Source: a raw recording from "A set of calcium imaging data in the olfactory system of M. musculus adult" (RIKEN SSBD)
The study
In vivo two-photon GCaMP imaging of the adult mouse olfactory system (sensory neurons, their axon terminals in glomeruli, mitral/tufted cells), comparing activity during nasal airflow and during odors at several dilutions.

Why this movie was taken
It is one trial of a concentration series in a tracheotomized mouse, with blank, octylamine and 'Pna' (probably phenethylamine) trials. This one is 'Pna' 1:300; odor and dilution are inferred from the file label. GCaMP3 reports calcium in olfactory bulb mitral/tufted cells (dendrites in glomeruli, inferred). Artificial sniffing, one cycle per 0.6 s (inferred). Stimulus times were not recorded; odor onset at about 55 s is an estimate from sampled trials of the series, and the offset is unknown. Both panels show the same 509 x 24 µm strip (0.66 µm per pixel). Top: gray fluorescence, fixed contrast, lightly smoothed. Bottom: dF/F against the mean of 48-53 s, 4 µm blur, detector offset not subtracted: black no change, red +30%, yellow +80%, white +150% or more, blue -25%, cyan -50%. 207 frames, 0.106 s apart, each the mean of 3 scans, cover 48.0-69.8 s of a 73 s recording. No motion or bleaching correction.

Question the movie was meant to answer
Does fluorescence change around the estimated odor time and, if so, where, in which direction and for how long?

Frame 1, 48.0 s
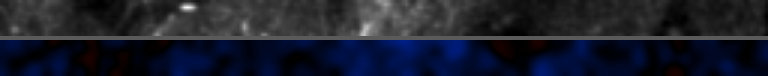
The mitral and tufted cells of this olfactory bulb are at rest before the estimated odor time, and their dendrites carry only baseline calcium. Each cell normally sends a dendritic tuft into a glomerulus, where axons of sensory neurons sharing one receptor type release glutamate onto it. Periglomerular and other local interneurons inhibit the tufts and the incoming axon terminals, so an odor can raise calcium in some glomeruli and lower it in others. GCaMP3 reports that calcium as fluorescence, lagging the spikes and synaptic input behind it.

The tracheotomy separates breathing from nasal airflow, so artificial sniffs set when odor reaches the epithelium. Airflow alone can also drive sensory neurons, so a rhythm may already be present. The trial asks what 1:300 'Pna' adds; if it is phenethylamine, other work shows that amine receptors (TAARs) feed a small group of dorsal glomeruli.

Now, patchy neuropil with a brighter middle region and a thin oblique process, probably a dendrite, shows resting fluorescence and anatomy rather than activity. Most of the strip sits slightly below its 48–53 s mean, with only scattered faint rises. This could be a low point in sniff-locked activity, but one frame cannot separate that from noise or slight tissue movement.

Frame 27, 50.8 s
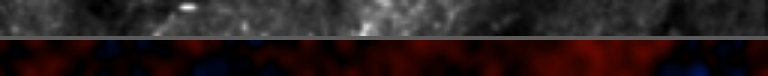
The mitral and tufted dendrites are not silent before the odor: the artificial sniffs already drive them. In the bright middle neuropil, calcium signal crests at about 48.2, 48.8, 49.4, 50.0 and 50.6 s, roughly 8-10% above its mean, and sinks about as far below in between, so the rhythm matches the 0.6 s sniff cycle. The dimmer neuropil swings less but keeps the same rhythm. At 50.6-50.8 s its crest is unusually strong and stops at a dark gap, perhaps the edge of a glomerulus.

In other work, airflow alone excites sensory neurons mechanically and locks mitral and tufted cells to the sniff (PMC7378796), which probably explains these swings. The end patch crests about 0.1 s after the middle, and the tissue around the oblique process hardly swings at all. Such differences in timing and strength fit separate glomeruli better than a shared movement of the tissue. An odor response must exceed this regular fluctuation or outlast it.

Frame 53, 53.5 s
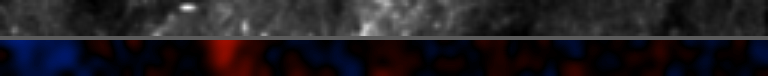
A small group of dendrites, or perhaps a single tufted cell, becomes active on its own while the surrounding neuropil keeps following the sniffs. The rise seen at 50.8 s in the dimmer patch has gone by 51.0 s, and the low at 52.1 s in the middle neuropil is one trough of the 0.6 s rhythm, followed by a deeper one at 52.8 s. Just beyond the oblique process, a spot about 15 µm wide lifts off its usual troughs from about 52.3 s and stands out by 53.0-53.1 s. It stays raised at 53.5 s, when its surroundings are back near baseline.

The spot rises by roughly 15-20%, and the same place brightens in the raw fluorescence. It still brightens and dims with each sniff, but from a higher level, so extra firing is added to the airflow drive. It is narrower than a typical mouse glomerulus. The rise precedes the estimated odor onset. Spontaneous firing is the likelier cause, because the same spot also has such episodes before the odor time in other trials of this series, at other moments.

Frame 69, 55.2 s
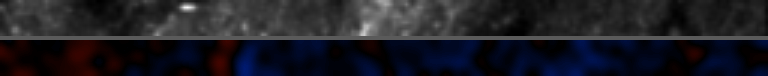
The small group of dendrites beyond the oblique process stays active for nearly three seconds in all, while the surrounding mitral and tufted neuropil keeps its regular sniff-driven fluctuation. The spot crests with the sniffs at about 53.6, 54.2 and 54.9 s and stays above baseline between them, fading by 55.2 s. That is long for one brief burst blurred by GCaMP3 decay, so repeated firing or sustained input is more likely. Tissue directly beside the spot dips at 53.9, 54.6 and 55.2 s, but these are its ordinary sniff troughs, no deeper than before, so they need neither local inhibition nor displacement.

Elsewhere the middle neuropil crests at 53.6, 54.2 and 54.9 s, 5-6% above baseline, and falls 5-10% below it in between, as it has since 48 s. The dimmer neuropil follows almost in step and the end patch about 0.1 s later. This is the airflow-driven rhythm of separate glomeruli, and no sustained odor response has emerged by the estimated onset.

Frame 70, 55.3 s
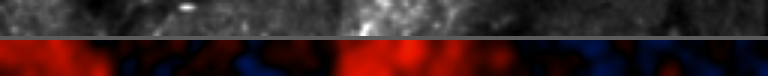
Two groups of mitral and tufted dendrites are activated almost together, probably by the first sniff to carry odor. Within about 0.1 s, calcium signal in the bright middle neuropil goes from slightly below baseline to roughly 20% above it, 30% at its strongest, and a stretch about 75 µm wide at the end nearer the oblique process rises almost as much. The rise comes when the next airflow volley was due, 0.4 s after the last crest, but exceeds any earlier one. Both groups brighten in the raw fluorescence while their structures stay in place, and the tissue between them barely changes, so movement is a poor explanation.

Each patch has a sharp edge and a width suited to a glomerulus, although the middle rise tapers into its dimmer neighbour and might span two. Sensory axons probably delivered a synchronous volley of glutamate, which the tufts within a glomerulus share. The dimmer neuropil farther along stays near baseline, so the input is selective. In a blank trial of this series the middle also rises now, but less than half as far as it soon does here, whereas the end patch stays flat. Part of the middle's rise may therefore come from switching the air stream or from residual odor.

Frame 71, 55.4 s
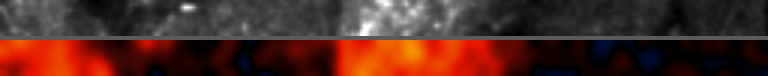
The two activated groups of mitral and tufted dendrites keep loading calcium, so the 55.3 s rise was the start of a growing response rather than a momentary flicker. A tenth of a second later, the bright middle neuropil has gone from about 30% to roughly 50-60% above baseline at its strongest, and the end patch reaches about 40%. One volley of sensory input could explain this, because GCaMP3 is slow to bind calcium; continued glutamate release and mutual excitation among tufts may add to it.

The dimmer flank of the middle neuropil, barely raised before, now joins at about 30%, making an active stretch some 110 µm wide. The flank could be a neighbouring glomerulus with weaker or later input, or the margin of the same one; because the detector offset lowers dF/F in dim tissue, its weaker rise is not decisive. Tissue between the patches shows only faint rises, and the far neuropil stays near baseline, so activation remains selective.

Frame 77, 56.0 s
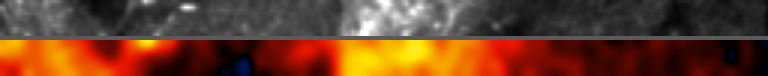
A second volley of sensory input probably reaches the activated dendrites, adding to calcium left by the first. Averaged over the bright middle neuropil, calcium signal peaks near 55.5 s at about 45% above baseline, sags to about 30% by 55.7 s, then climbs to nearly 70% at 56.0 s, with 80-90% at its strongest. The crests lie 0.5 s apart, close to the 0.6 s sniff. The second rise is smaller than the first, about 35-40% against 50%, so the higher peak comes from summation on an incompletely decayed GCaMP3 signal rather than from stronger input. The end patch sags less and reaches about 50%, 70% at its strongest.

Between this patch and the oblique process, a small spot of dendrites brightens to around 80%, and a thin process leading from it rises too, while the dark tissue beside it rises less; these dendrites may belong to the activated tufts. The far neuropil dips weakly around 55.7-55.8 s and then reaches about 10%, just above its earlier crests, so a weak response may be starting there. A small bright structure between the patches stays below baseline instead, as if inhibited.

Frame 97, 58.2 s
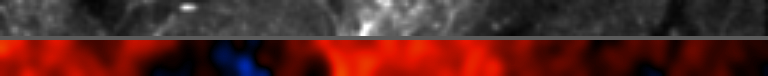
The activated dendrites now sustain their response, each sniff lifting calcium back to a slowly declining crest. In the middle neuropil the average signal crests at about 65% above baseline at 56.6 s, 60% at 57.2 s and 56% at 57.8 s, with troughs near 38% between them, and is in the next trough, about 28%, at 58.2 s. The end patch and the dendritic spot by the oblique process pulse with the same 0.6 s rhythm, about 0.1 s later, but decline faster, the end patch from near 50% to 34% at its crests. Weaker sensory output through adaptation, presynaptic inhibition of the axon terminals, or falling odor could each explain the decline.

The far neuropil has joined: from 56.7 s it crests at about 20% with every sniff and falls to 5-8% between them, far more than before the odor. In a blank trial of this series it does not, so these dendrites probably receive weak odor input on the same sniffs. The small bright structure between the patches stays dim and has lost the sniff rhythm it had at rest. It keeps its position, so inhibition or lost airflow drive is likelier than displacement.

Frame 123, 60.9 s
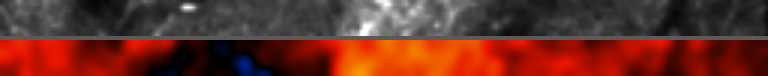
The mitral and tufted dendrites stay active more than five seconds after the response began, and every sniff still delivers a volley. In the middle neuropil, the average calcium signal crests at about 55% above baseline at 58.4 and 59.0 s and at about 50% at 59.6, 60.2 and 60.8 s, with troughs of 25-32% at 58.2, 58.8, 59.3, 60.0 and 60.6 s. The crests are 0.6 s apart and fall only slowly, so most of the early decline is over and the input has settled to a nearly constant strength per sniff.

The end patch keeps the same rhythm about 0.1 s later, with crests of 22-31% and troughs near 12-18%, so it has adapted more than the middle. The far neuropil does not decline: it crests at 22% at 58.5 s and 26% at 60.3 s, with troughs near 8%. Its weak odor-driven input therefore adapts less. The small bright structure between the patches stays 10-15% below baseline and does not follow these swings, which fits steady inhibition better than displacement.

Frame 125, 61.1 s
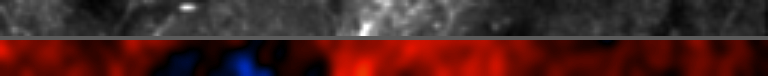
The mitral and tufted dendrites are between volleys of input, so calcium falls quickly rather than holding its plateau. In 0.2 s the average signal in the middle neuropil drops from about 46% to 22% above baseline, having crested near 52% at 60.8 s, while the end patch and far neuropil fade to around 10%. The last trough was at 60.6 s, so this is the next in the series of sniff-driven troughs, only slightly deeper than the recent ones.

The fall is shared across regions but steepest where the response was largest, as expected if sensory axons pause together between sniffs and calcium is cleared. A fall of this size recurs in every cycle, and the nearby bright structure by the oblique process keeps its brightness and position, so tissue movement is not needed to explain it. The small structure between the patches dims slightly further with the fall. The middle dendrites remain clearly above baseline, so the odor response has not ended.

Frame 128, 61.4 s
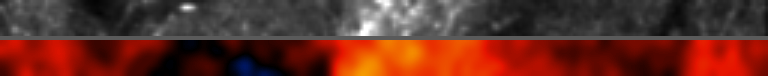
Another sniff-driven volley reaches the middle glomerulus, but the input to other groups is changing. Averaged over the middle neuropil, calcium signal lifts from about 22-26% above baseline at 61.1-61.2 s to 42% at 61.3 s and 45% at 61.4 s, 0.6 s after the last crest and a little weaker. The far neuropil reaches only about 13% on this sniff, half its recent crests, so odor may already be leaving the air stream.

Dendrites beyond the dark gap do the opposite. They had swung weakly around 8-13%, and now rise from about 9% at 61.1 s to 26% at 61.3-61.4 s, stronger than on any earlier sniff. The sharp border suggests a separate glomerulus. The same burst occurs at this moment in other trials of this odor but is only a few percent in a blank trial, so it is evoked rather than spontaneous, perhaps by a change in the delivered air.

The end patch recovers slightly later, to about 20%, keeping its 0.1 s lag. The small structure between the patches dims a little less as its neighbours rise.

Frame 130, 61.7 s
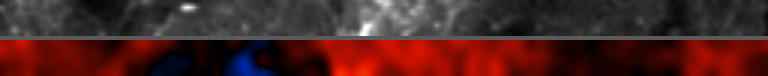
The mitral and tufted dendrites fall from this crest as the volley ends. Calcium signal in the middle neuropil drops from about 45% above baseline to 35% at 61.5 s and 23% at 61.7 s, the level where earlier troughs turned. Crests at 60.8 and 61.4 s lie 0.6 s apart, as throughout the response, so sniff-locked input explains these swings. The far neuropil falls to about 6%, back within its pre-odor range.

The dendrites beyond the dark gap fade from 26% to about 16%, while the end patch slips more gently to around 14%, keeping its slight lag behind the middle. The small structure between the patches dims again and a second, weaker dip appears beside the oblique process. Both lie in tissue that the odor does not excite and that lost its own sniff rhythm, so a local inhibition that persists as long as the odor input is a reasonable guess. The middle dendrites remain above baseline, so the odor response continues.

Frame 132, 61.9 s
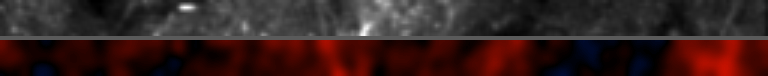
The middle mitral and tufted dendrites lose most of their remaining odor response instead of turning upward from the usual trough level. Their average calcium signal falls from about 23% above baseline to 13% at 61.8 s and 7% at 61.9 s, the lowest since the response began, with only narrow flanks higher. The next volley is not due until about 62.0 s, so the deeper fall means that the sustained odor drive beneath the rhythm is going. Odor delivery is probably ending.

The end patch sinks to about 3% and the neuropil before the dark gap to baseline. Dendrites beyond the gap instead hold near 16%, which supports a separately driven glomerulus.

At the same moment the small bright structure between the patches recovers from well below baseline to slightly above it, and the spot beyond the oblique process begins to rise. The same rebound at this time occurs in other trials of this odor, and neighbouring structures keep their brightness. Release from odor-evoked inhibition is therefore likelier than a shift in focus.

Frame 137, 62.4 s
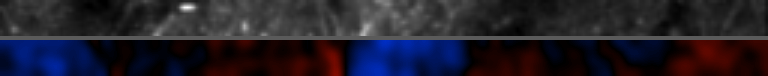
The two groups of mitral and tufted dendrites most strongly activated by the odor now fall below their resting calcium, so excitation has given way to suppression. The sniff due at 62.0 s leaves hardly a crest in the middle neuropil, at about 8%. The end patch crosses baseline around 62.0 s and the middle at 62.2 s; by 62.4 s both average about 10% below it, 15-20% at their lowest, and darken in the raw fluorescence. Odor has probably ended, although the offset is unknown. Adapted sensory neurons or inhibited axon terminals could lower the excitatory drive. In other work, suppressed mitral and tufted calcium was nearly always accompanied by reduced glutamate input (PMC8059884).

Tissue that the odor left unexcited behaves differently. Around 62.0-62.1 s the spot beyond the oblique process and the small structure beside it rise by about 10-15% and regain a sniff-like pulse, as if released from inhibition. A narrow process bordering the middle stays about 10-15% above baseline, decaying slowly after its own odor response. The middle's dimmer flank is spared, and dendrites beyond the dark gap fade from 16% to about 6%.

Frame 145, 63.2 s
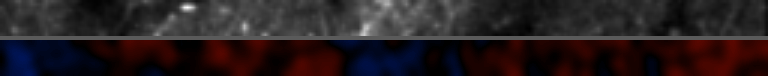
The most strongly odor-activated dendrites stay suppressed, but the sniff rhythm continues on top of the suppression. Average calcium signal in the middle neuropil recovers from about 11% below baseline at 62.4 s to 2% below at 62.6 s, sinks to 14% below at 62.9 s and returns to 3% below at 63.2 s. Averaged over a sniff, it lies about 9% under its pre-odor level. The end patch has a smaller swing, recovers about 0.1 s later and averages about 6% below.

Crests 0.6 s apart and nearly as tall as before the odor show that airflow-driven input still reaches these tufts. Adapted sensory neurons, inhibited axon terminals or inhibited tufts could lower the level without stopping the rhythm.

The tissue between the patches and the far neuropil swing the same way, at or above baseline, so suppression remains confined to the two patches. The spot beyond the oblique process is raised again at 62.6 s, by about 13%, and pulses with the sniffs. The 63.2 s level in the middle only matches the crest at 62.6 s, so lasting recovery is not established.

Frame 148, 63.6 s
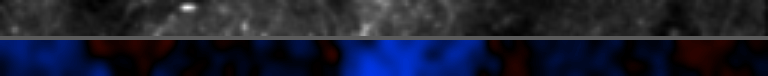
The mitral and tufted dendrites pass into another sniff trough, so the partial recovery at 63.2 s was a crest of the rhythm rather than the end of suppression. Average calcium signal in the middle neuropil sinks from about 3% below baseline to 15% below by 63.6 s, about 20% at its lowest, and the end patch to roughly 8% below. This trough comes just over 0.6 s after the one at 62.9 s and is about as deep, so it fits the sniff cycle and shows no recovery yet. Before the odor the same troughs reached only about 10% below.

Suppression in the middle now spans about 90 µm, close to the width the odor activated, and reaches toward the dimmer flank, so its earlier sparing is weaker evidence for a separate glomerulus.

Tissue between the patches, the far neuropil and the dendrites beyond the dark gap also decline, by about 5-8%, to near or slightly below baseline. Part of this fall is thus shared, as expected when airflow-driven input pauses everywhere, while the lasting deficit stays concentrated in the two odor-activated groups.

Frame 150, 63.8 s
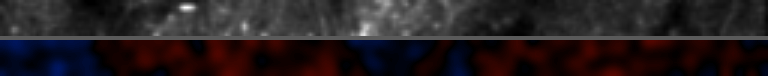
Another volley of airflow-driven input reaches the mitral and tufted dendrites, lifting even the suppressed groups, so 63.6 s was the bottom of the trough. Average calcium signal in the middle neuropil climbs from 15% below baseline to 9% below at 63.7 s and close to baseline at 63.8 s. This is 0.6 s after the 63.2 s crest and slightly higher, which fits the sniff rhythm and hints that suppression is lifting there.

The tissue between the patches and the far neuropil rise by about 6%, to slightly above baseline, so the middle's gain of about 14% is more than twice its neighbours', as it was before the odor. Small structures between the patches brighten with the volley, as they did with each sniff at rest.

The end patch has gained only about 4% and is still roughly 4% below baseline. It has run about 0.1 s behind the middle throughout, so its low value here reflects its later sniff phase rather than a slower recovery from adaptation or inhibition.

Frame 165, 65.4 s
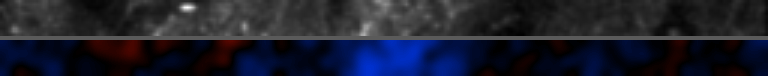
The rhythm keeps carrying the middle dendrites up and down, and suppression there is lifting only slowly. Their average calcium signal crests near baseline at 63.9 s, about 5% above it at 64.4 s and 2% above at 65.0 s, but falls to about 11% below at 64.2 and 64.7 s and 13% below at 65.4 s. Averaged over a sniff, they remain about 4% below their pre-odor level, against 9% below at 63 s. The troughs are 0.6 s apart, as airflow-driven sniffs predict.

The end patch crests slightly above baseline at 64.0, 64.5 and 65.0-65.1 s, each time just after the middle, and averages only 1% below. Adaptation or inhibition probably outlasts the odor longer in the more strongly driven middle.

Just beyond the oblique process, the spot that was active at 53-55 s becomes active again. From 64.3 s it stays raised even between sniffs, reaches about 15% at 65.0 s and drops to 5% by 65.4 s. An episode like the first, long after the odor, favours recurring spontaneous activity on top of the airflow drive over early odor input then.

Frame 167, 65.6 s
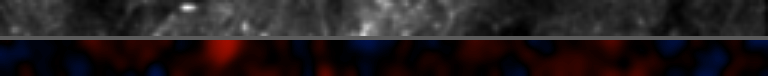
Another volley of airflow-driven input reaches the mitral and tufted dendrites, lifting the middle group out of its trough. Its average calcium signal climbs from 13% below baseline to 7% below at 65.5 s and back to baseline at 65.6 s, 0.6 s after the last crest. Its crests have been at or just above baseline since 63.9 s, so this is another turn of the rhythm and not by itself a lasting recovery. The far neuropil rises too, by about 4-5%, and small structures between the patches brighten with the sniff as they did at rest.

The small group of dendrites beyond the oblique process rises slightly ahead, to about 13% at 65.5 s and 16% at 65.6 s, and brightens in the raw fluorescence. It had faded to about 5% in the trough, so it follows the sniffs, yet from a raised level, as if airflow drive were added to a spontaneous episode. The end patch follows about 0.1 s behind the middle, 5% below baseline at 65.5 s and nearly back at 65.6 s.

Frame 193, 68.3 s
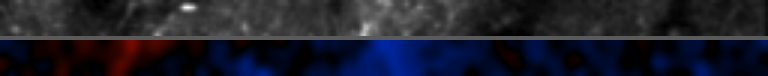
The suppression of the middle mitral and tufted dendrites is wearing off, leaving mainly the airflow-driven rhythm. Average calcium signal there crests about 3-6% above baseline at 66.2, 66.8, 67.5 and 68.0 s, with troughs of 9-11% below at 66.0, 66.5, 67.1, 67.7 and 68.3 s, 0.6 s apart. Before the odor the swing was from about 9% below to 8% above, so only the crests are still a little low. Averaged over a sniff, the middle lies about 2% under its old level.

The end patch keeps its own phase, about 0.1 s later, and now averages about 4% above baseline around 67 s, with crests of 8-9% at 66.9 and 67.5 s. It has passed through its suppression to a slight overshoot.

The small group beyond the oblique process loses its raised level by about 66.4 s. Dendrites on the near side of that process rise slowly instead, from about 4% at 65.6 s to 9% at 68.3 s in a thin fibre, without following the sniffs. The fibre brightens in place, so slow calcium accumulation is a better guess than displacement.

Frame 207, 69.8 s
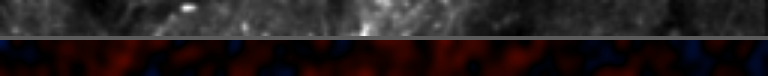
The mitral and tufted dendrites are back to mainly airflow-driven fluctuation, with the suppression nearly spent. Average calcium in the middle group crests about 3-5% above baseline at 68.6, 69.2 and 69.8 s and falls to about 10% below at 68.9 and 69.5 s. These troughs match those before the odor, while the crests are still slightly lower, so a sniff average 3-4% below baseline may be lingering suppression or a little bleaching.

The end patch is still up at 68.8 s, when the middle is already low, because it keeps its 0.1 s lag; this constant difference in sniff phase favours separately driven glomeruli over movement. The neuropil before the dark gap crests at about 8% at 69.3 s, as high as its strongest pre-odor crest, then is back by 69.5 s. The raised band near the oblique process ignores the rhythm and stays 5-9% up along a thin fibre that keeps its position, so slow persistent calcium is likelier than displacement.

Overall, this trial shows about seven seconds of selective excitation pulsing with every sniff, then modest suppression in the same groups that fades over several seconds.

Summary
In the olfactory bulb, sensory axons excite the dendritic tufts of mitral and tufted cells within glomeruli, while local interneurons restrain both axons and tufts. GCaMP3 reports the resulting calcium with a lag. From 48 to 55.2 s the dendrites already pulsed with the 0.6 s artificial sniffs, by about 8-10% in the bright middle neuropil and about 0.1 s later in the end patch, probably driven by airflow. One spot about 15 µm wide was also active from 52.3 to 55.1 s. At 55.3 s the middle and the end patch rose together. Averaged over the middle, calcium reached about 45% on the first sniff and nearly 70% at 56.0 s, as successive volleys summed, then pulsed with every sniff between about 25-40% and 45-65% until 61.4 s. The end patch reached about 50% and declined faster. Far neuropil joined from 56.0-56.7 s with weak pulses of about 20-25%. Calcium fell through baseline at 62.0-62.2 s and both groups became suppressed, by about 9% (middle) and 6% (end) when averaged over a sniff. The rhythm continued on top. The end patch was near baseline by 64-65 s, and the middle's suppression was nearly spent by 67-69.8 s.

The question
The movie answers this clearly for the changes and only partly for their cause. Fluorescence rises at 55.3 s, close to the estimated odor time, in the middle neuropil with its dimmer flank, in the end patch and in a small group by the oblique process, and weakly in the far neuropil. The rise lasts about seven seconds. The middle and end patch then fall below baseline (62.4-63.6 s), briefly in the end patch and for about four to five seconds in the middle. A small bright structure between the patches falls during the whole response (about 10-12%) and recovers at 61.9 s. A blank trial of this series shows what is not specific: its middle also rises at this time, to about a third as much on average, and then sinks by a similar 11%. Its end patch rises only slightly, its far neuropil does not respond, and the small structure brightens instead of dimming. The end-patch and far responses and the dimming are therefore best attributed to the odor, whereas part of the middle's rise, and its later suppression, may come from switched airflow or residual odor. Trials labelled 1:2700 and 1:8100 give an equal middle and a larger end-patch response, so this movie does not sit on a simple rising dose curve. Stimulus times were not recorded.

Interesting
First, the sniff rhythm has a fixed phase in each group: the end patch lags the middle by about 0.1 s before, during and after odor, and in the other trials too. My confidence is high that the lag is real, because lateral movement does not follow the sniffs. Its cause, different receptors or different airflow, is a guess. Recorded sniffs, with airflow stopped in some trials, would test it.

Second, the small structure between the patches dims and loses its rhythm exactly while the odor excites its neighbours, then rebounds as the response ends, and does the same in other trials of this odor. Lateral inhibition or reduced glutamate input could do this. My confidence is fairly high in the pattern and low in the mechanism. In other work, suppressed tufts usually had reduced glutamate input (PMC8059884), so imaging glutamate and calcium together would test it.

Third, dendrites beyond the dark gap show a burst to about 26% at 61.3-61.4 s, just as the far neuropil weakens. It recurs at the same time in other trials of this odor but is weak in the blank. They respond strongly to octylamine in another trial, so a trace of odor released when the air stream switches is possible. My confidence in that is low. Recording the valve and odor concentration would test it.

